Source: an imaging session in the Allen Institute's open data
# A motor cortex neuron that fired hardest when firing delayed the reward

For 21 minutes, one neuron in a mouse's motor cortex controlled a water spout. When the cell was active during a trial, the spout moved towards the mouth. The mouse earned water on 81 of 88 trials, which looks like an ordinary success for a brain-computer interface.

Yet only 14% of the neuron's calcium signal fell within trials, or 26% counting the tail that spilled into drinking. Most of it, 63%, came in long volleys of bursts between trials, when activity moved nothing and actually kept the next trial from starting. These volleys stalled the task for a quarter of the session, and several other cells joined in. The same neuron thus served two patterns of local activity: a brief response at the start of a trial, which earned water, and an intensified form of its resting activity, which ran on for tens of seconds and postponed it.

## The circuit and the task

The cells lie 125 micrometres deep in primary motor cortex, in upper layer 2/3. Excitatory neurons in this layer combine input from sensory cortex and thalamus, excite one another, and drive the deeper neurons that project to the brainstem and spinal cord. In this male mouse, nearly six months old, excitatory cells made the calcium indicator GCaMP6s. Twenty-one hand-picked cells were followed at 19 images per second, through 3.4 minutes of rest and later through the task. Activity is given as ΔF/F, the rise in fluorescence relative to baseline, so that 1.0 means a doubling. The indicator is slow, and a "burst" here means a large calcium transient whose spikes cannot be counted.

Each trial began with the spout withdrawing, followed 0.18 seconds later by a tone. Whenever one chosen cell, the conditioned neuron, exceeded a threshold, the spout stepped closer, faster for stronger activity. Nine steps, about 6 millimetres, within ten seconds brought water within reach. After time to drink and a further pause, usually of two to three seconds, a second rule applied: the next trial could not begin until the conditioned neuron had stayed below threshold for half a second.

Other work with this task shows that mice raise the conditioned neuron's activity within tens of trials, that few surrounding cells change as much, and that local connections change too (Daie and colleagues, 2026, preprint). In that study, lingering activity lengthened the interval between trials by about one second on average.

This mouse came to the task straight from a poor run. Minutes earlier it had succeeded on only 7 of 34 trials, apparently with a different neuron in control. No activity records from that attempt are available.

## The conditioned neuron blocked its own task

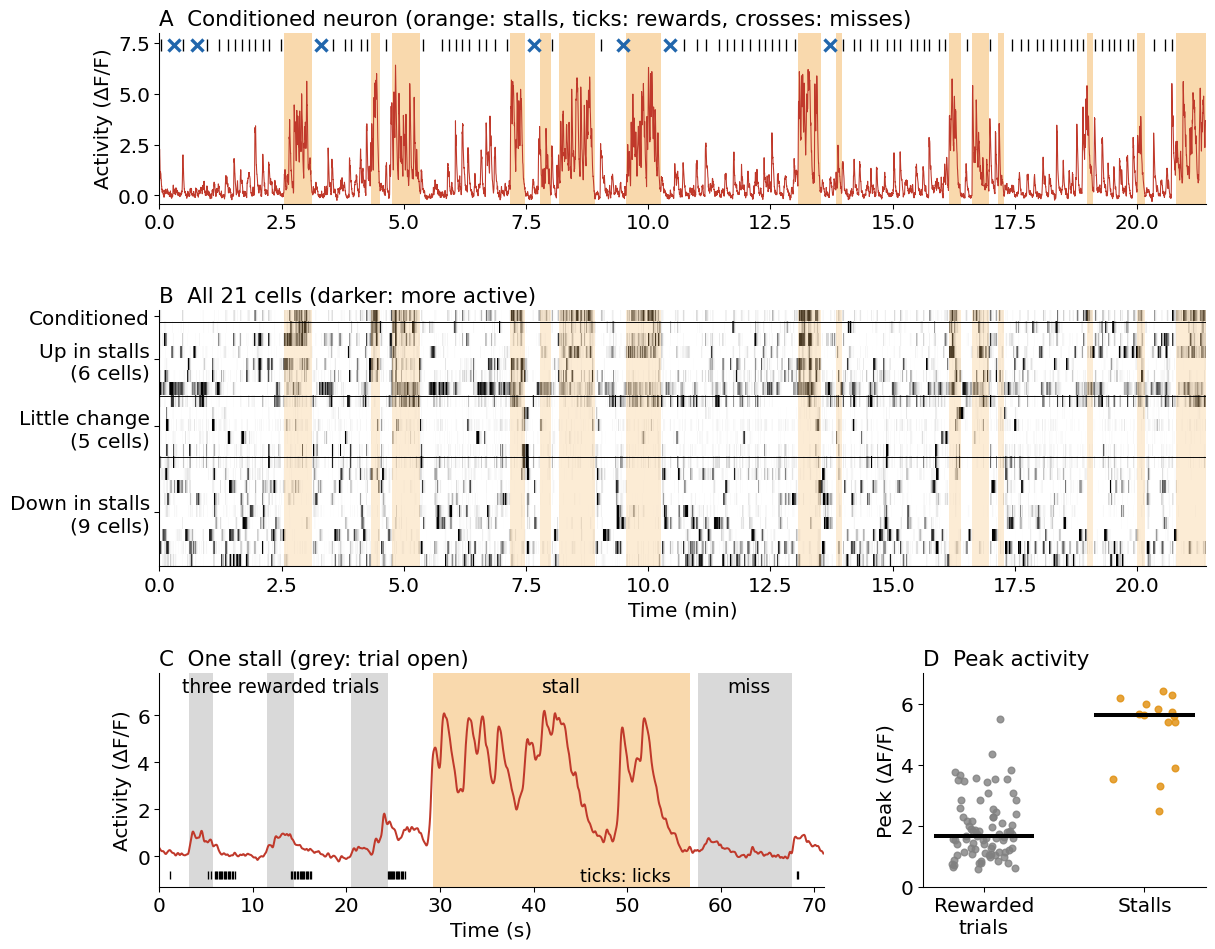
On 46 trials the neuron was quiet when required, and the wait was as short as the rule allowed. On 15 occasions it held up the task for more than five seconds. These stalls lasted a median of 19 seconds, and the longest lasted 44. Together they took 329 seconds, almost exactly as long as all 88 trials were open, which was 338 seconds. Seven began in the first half of the session and eight in the second, and the recording ended in the middle of one.

The neuron averaged 2.45 ΔF/F in stalls, 0.52 in trials and 0.81 at rest. During a stall it produced a burst about every 2.8 seconds, with no steady rhythm. The typical burst peaked near 4.5 and a stall's largest near 5.6, against 1.7 for the peak of a rewarded trial. The first burst came about three seconds after drinking, or an unrewarded trial, had ended.

A stall is defined by the neuron being active, so some of this contrast is built in. The resting cell offers a fairer comparison. It already fired in volleys, and under the same rule it would have stalled 20 to 30% of trials, against 17% in the task. Stalls stood out by their strength and probably their length. Resting volleys were roughly half as strong, and the longest lasted 12 to 20 seconds, depending on which of the session's thresholds is applied. Six of the 15 stalls lasted over 27 seconds, though the short rest gave less chance of such extremes.

The mouse was not licking for more water. Nine stalls contained no lick at all, and the overall rate was 0.1 licks per second, against 6.8 while drinking. The brain also jittered less from side to side than at other times, which suggests a fairly still animal. The focal plane did shift by nearly a micrometre in stalls, but at matched focus the neuron was still three to five times more active inside them than outside.

A likely explanation is that this cell favours a quiet, waiting state, and that the task's rule protects that state. While the cell fires, the apparatus withholds the spout movement and tone that might interrupt it. There is a precedent for such cells: in whisker motor cortex, about half of layer 2/3 neurons reduce their firing when whisking begins (Sreenivasan and colleagues, 2016). Quiet alone does not explain why stalls were twice as strong as resting volleys, however. Perhaps reward had strengthened whatever drives the cell, and the mouse was repeating a small movement or an internal effort at the wrong time. That is a guess.

## A stall was a state of the local network

Six of the other 20 cells became more active in stalls, reaching 1.4 to 3 times their usual level. Nine became less active, and five changed little. The 20 cells together gave the state away without the conditioned neuron. In stretches of recording kept aside for testing, their joint activity ranked a stall moment above another moment 90% of the time, where chance is 50%. Against ordinary pauses between trials, the figure was still 83%. Their pattern of activity in stalls resembled rest, with a correlation across cells of 0.80, more than it resembled the remainder of the task, at 0.35.

One of the six, called the partner here, rose and fell with the conditioned neuron burst by burst, with a correlation of 0.59 within stalls. It had also been the neuron's closest match at rest, at 0.44. It is a separate source of signal, since in one stall it stayed almost silent while the conditioned neuron burst strongly. Nor were the bursts a general glow from surrounding tissue. In 14 of the 20 other cells they left a rise no larger than 4% of that in the conditioned neuron.

Two results argue against a fixed group of cells that shuts down its rivals. First, apart from the partner, correlation with the conditioned neuron at rest did not tell which cells would join a stall, and the members varied from one stall to the next. Second, seven of the nine cells that fell were nearly as quiet at the end of ordinary pauses. They probably just lacked the trial events that normally drive them. A shared input that changes with the animal's state, reaching some cells more than others, would account for the pattern.

The neuron that apparently controlled the earlier, failed attempt was also a stall cell. It tripled its activity in stalls and had no response to the start of a trial. Experimenters using this task deliberately choose cells that are active but weakly tuned to trial start, and that choice may tend to select cells of this kind.

## The first half second foretold the trial

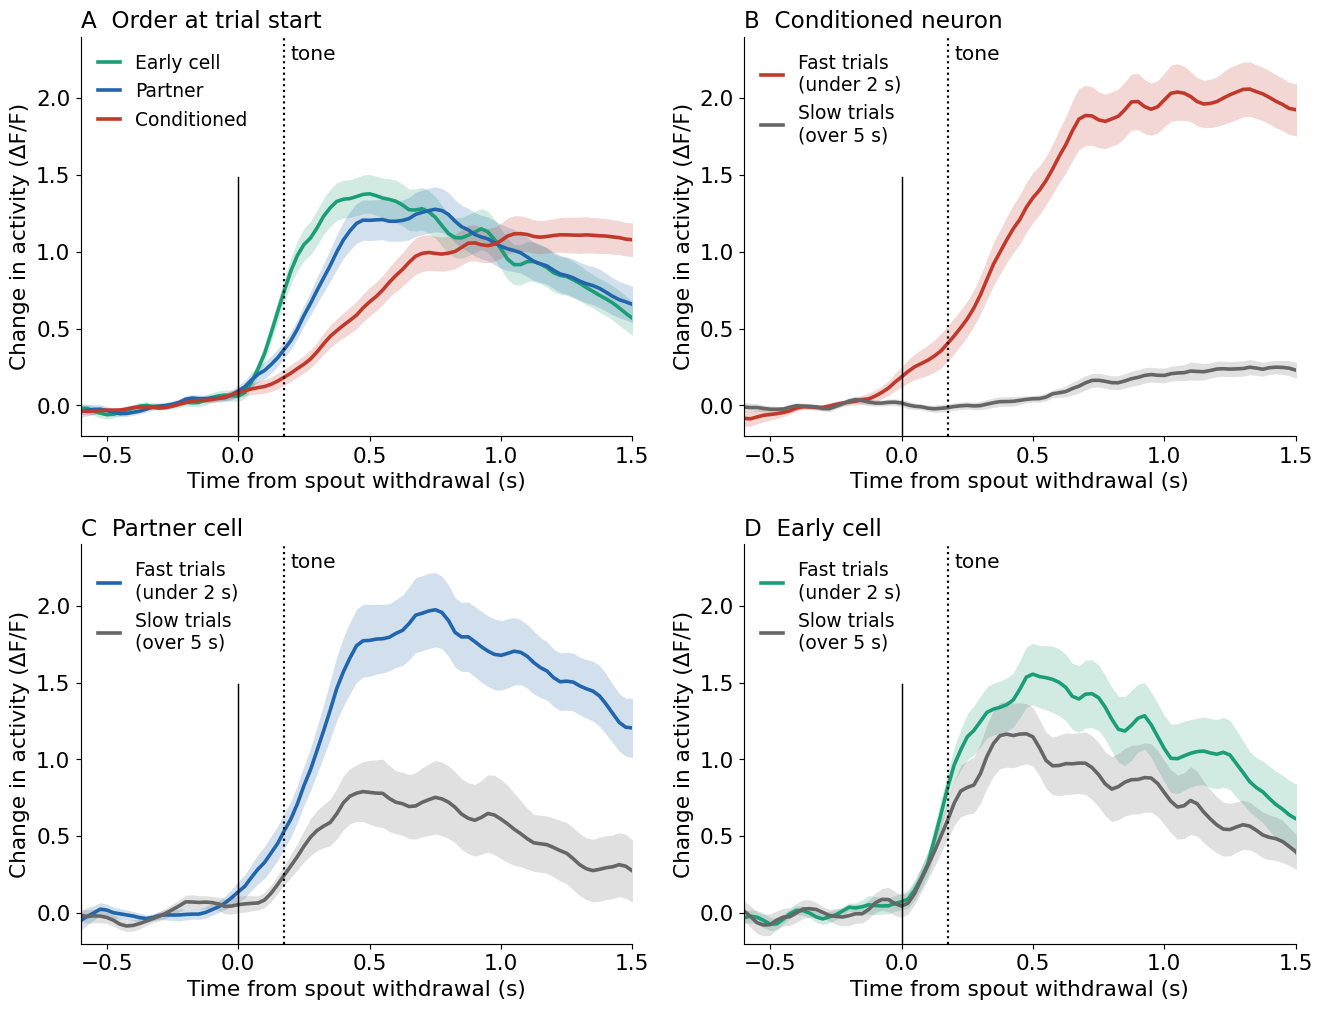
The start of a trial set off a loose sequence. One neuron, the early cell, reached half of its average response 0.17 seconds after the spout began to withdraw. The partner followed at 0.27 seconds and the conditioned neuron at 0.44. They kept this order on 12 of the 24 trials in which all three responded strongly. The early cell was already rising before the tone, so its trigger was probably the sound or touch of the moving spout. In all, 16 of the 21 cells brightened reliably at trial start, though only nine did so by more than 0.25 ΔF/F. The smaller rises could come from surrounding fibres.

The sequence did not always reach its end. On trials completed within two seconds, the conditioned neuron rose by 1.57 in the second after the tone, and on six of these 37 it had a head start. On trials that took over five seconds or failed, it rose by 0.11. That much follows from the rule, because this cell moves the spout. But the partner, which had no control over the spout, showed the same split, at 1.61 against 0.59. The early cell responded well on both kinds of trial, at 1.29 and 0.93. The bands in the figure show standard errors.

Activity of the other 20 cells in the first half second after withdrawal predicted how long the trial would take, with a correlation of 0.38 on trials kept aside for testing. The partner alone did about as well, and the 20 added almost nothing to the conditioned neuron's own early rise, which scored 0.72. Their activity in the second before withdrawal had no detectable predictive value, although it did in the larger populations of Daie and colleagues.

So slow trials were not trials whose start went unnoticed by the cortex. The signal arrived, and then failed to recruit the conditioned neuron and, in part, its partner. This could reflect a variable step within the local circuit, or a difference in how the mouse reacted to the spout. The order of the three cells does not show that one excites the next.

## The neuron gained timing more than success

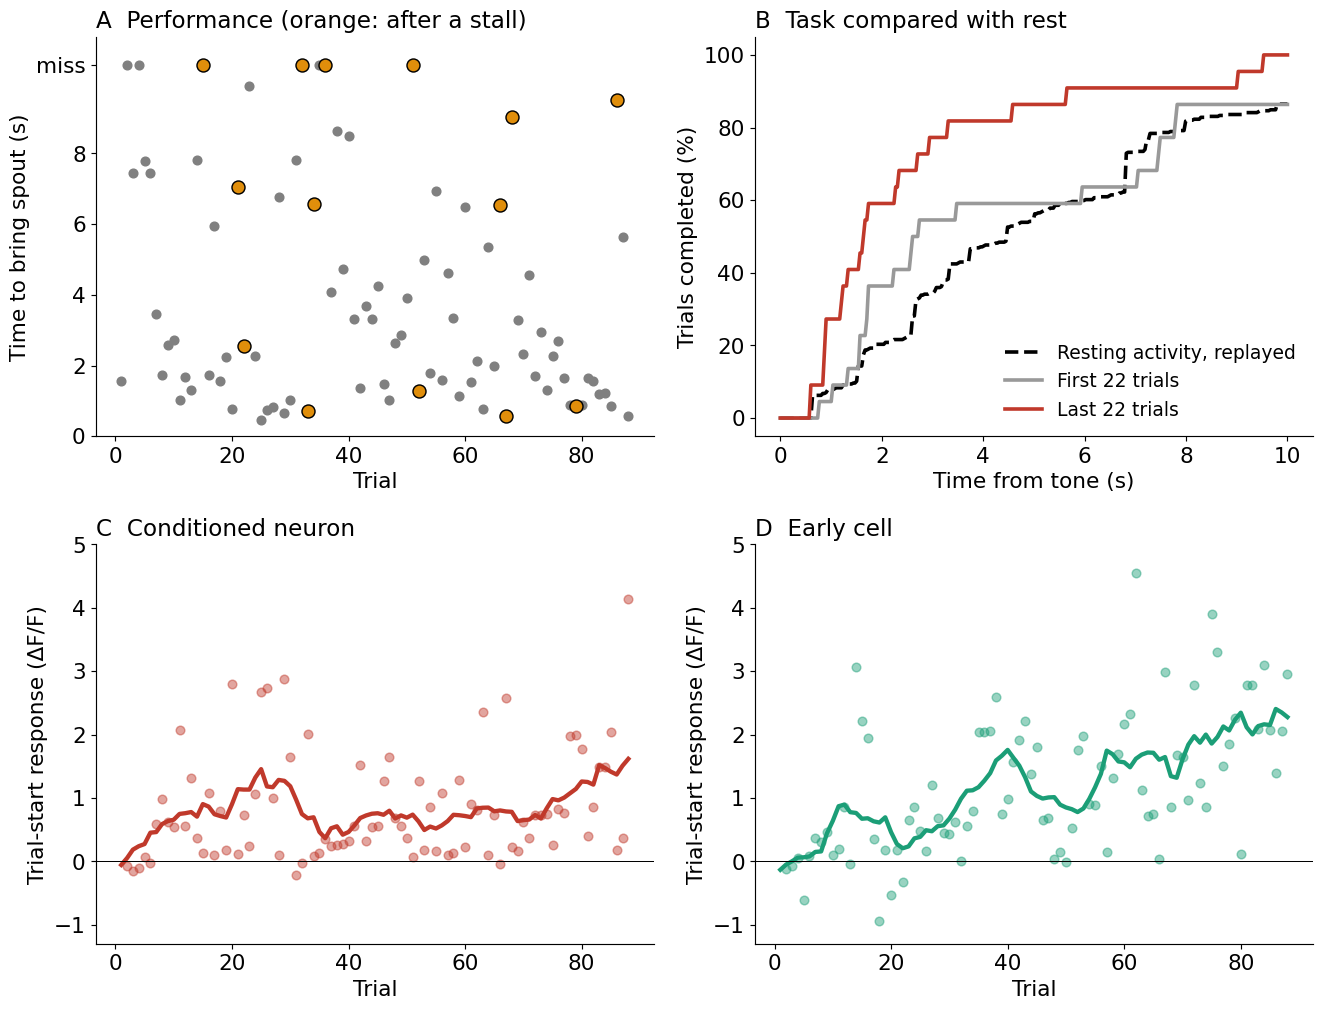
A success rate of 92% says little about learning here. The conditioned neuron's fluorescence, passed through the spout's rule, reproduces the outcome of 87 of the 88 real trials, with a typical timing error of 0.06 seconds. Its resting activity, passed through the same rule, would have succeeded on about 86% of trials, with a plausible range of 70 to 98%. The threshold, only about 0.35 above baseline, was low enough for the cell to earn water before the day's training began.

What the task added was speed. Resting activity would have needed a median of 4.5 seconds and finished within two seconds on 20% of trials. The real neuron needed 2.6 seconds and finished within two on 42%. Over the last 22 trials it needed 1.6 seconds and never failed.

Much of the change came early. The first trial was fast, but on trials two to six the neuron had no response to trial start, averaging −0.06, and the median trial took 7.8 seconds. On trials seven to fifteen its response averaged 0.80 and the median trial took 2.6 seconds. The partner began responding over the same few trials, while the early cell stayed weak until trial 14. From then on, performance swung between good and poor stretches, and neither trial time nor the conditioned neuron's response showed a reliable further trend. The threshold was raised twice, by 15% in total, but the cell's baseline brightness crept up too, and by the end the task had eased. At constant difficulty, the last 22 trials would have taken about two seconds.

A response that appears in two cells at once, within two minutes, could come from the mouse re-engaging after its earlier failures, or recalling a reaction it already knew. Rapid synaptic change is also possible. Five slow trials are too narrow a base for choosing between these accounts.

## The steadiest growth was in a cell that controlled nothing

The early cell kept changing long after the conditioned neuron had levelled off. Its trial-start response grew from 0.37 in the first quarter of the trials to 2.05 in the last, while the conditioned neuron's went from 0.60 to 1.12. Its rank correlation with trial number was 0.59, the highest of all 21 cells, against 0.24 for the conditioned neuron.

The cell did not simply become easier to see. Its largest signals away from trial starts held steady across the three thirds of the session, at 3.9, 3.8 and 3.7. The image did drift sideways, and the response dipped for a while when the image returned to centre. But at matched image positions, the response was still about four times larger in the second half than in the first.

This growth bought no measurable advantage on individual trials. Once the trend over the session is allowed for, the early cell's response was unrelated to trial time, with a correlation of 0.04. One possibility is that it reflects the growing significance of the withdrawing spout as a sign of water to come. Another is that reward strengthens inputs to any cell active shortly beforehand, whether or not that cell caused the reward. The result does not overturn the published finding that conditioned neurons change more than most of their neighbours, but it shows that the chosen cell need not change the most.

## Trials after a stall tended to be slow

Stalls may have carried a second cost. Of the 14 trials that followed one, nine took longer than six seconds or failed, compared with 14 of the 73 that followed shorter waits. The median trial time was 6.8 seconds after a stall and 2.3 otherwise. The early cell responded about as strongly as usual on these trials, so the start signal was still arriving.

The evidence is suggestive only. The difference in trial time is marginal (p = 0.07, and 0.1 to 0.2 at a constant threshold), and four trials after stalls finished within 1.3 seconds. Four of the session's seven misses came directly after a stall, but three of those would have succeeded had the threshold not been raised a second time.

Tens of seconds of bursting could leave a neuron adapted and harder to excite, but the fast trials show that any such fatigue was not inevitable. The rule itself offers a simpler account. It ends a stall only when the cell falls silent, and so it tends to ask for activity just as the network has left the state that supplies it.

## Other cells marked the end of drinking

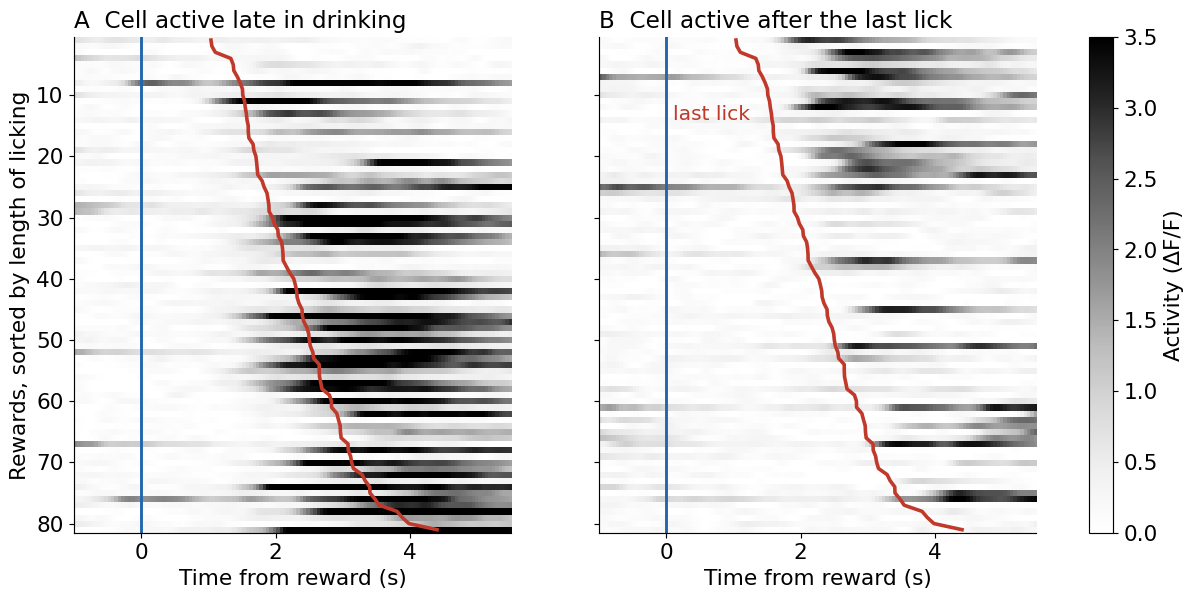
Between the reward and any stall, other cells took over. One became active after 48 of the 81 rewards, starting a median of 1.9 seconds after the water arrived and 0.6 seconds before the last lick. Its onset moved only modestly with the length of the licking bout. This cell was essentially silent at rest, never exceeding 0.5 ΔF/F, yet it reached 5.0 in the task.

A second cell waited for licking to stop. It responded after 28 rewards, about 0.45 seconds after the last lick, and its onset came 0.86 seconds later for every extra second of licking. A third behaved similarly after 25 rewards. Neither responded clearly after any of the seven misses. Licking bouts shortened from 2.9 to 1.7 seconds across the session, perhaps as thirst eased, which helps to separate the end of licking from a fixed delay after reward.

These cells probably follow the actions that close a drink, such as swallowing or resettling the jaw and paws. Signals related to the end of licking bouts are known in the cerebellum (Gaffield and colleagues, 2022), though nothing here identifies a source. Both cells that followed the last lick were among the six that rose in stalls, but their responses did not announce one. Stalls followed about 15% of rewards whether or not these cells responded, and also three of the seven misses, when there was nothing to drink.

## What remains open

These results come from one session in one mouse, and the 21 cells were chosen by hand, so the fractions do not describe layer 2/3 as a whole. No video, pupil measurements or cell positions were available. Arousal and small movements therefore remain possible causes of both the stalls and the trial-start responses. The apparatus also issued a command for stimulating light during every pause, and the mouse had received an unidentified virus. The records do not say whether a lamp was connected. The command left no visible mark in the fluorescence, but longer commands, and so longer pauses, went weakly with longer waits (correlation 0.23).

Within those limits, the conditioned neuron did not behave like an independent switch. It shared its rewarded bursts with a partner and its unrewarded volleys with a wider group. It came to fire at the right moment within a few trials, but in 21 minutes it never stopped firing at the wrong one.

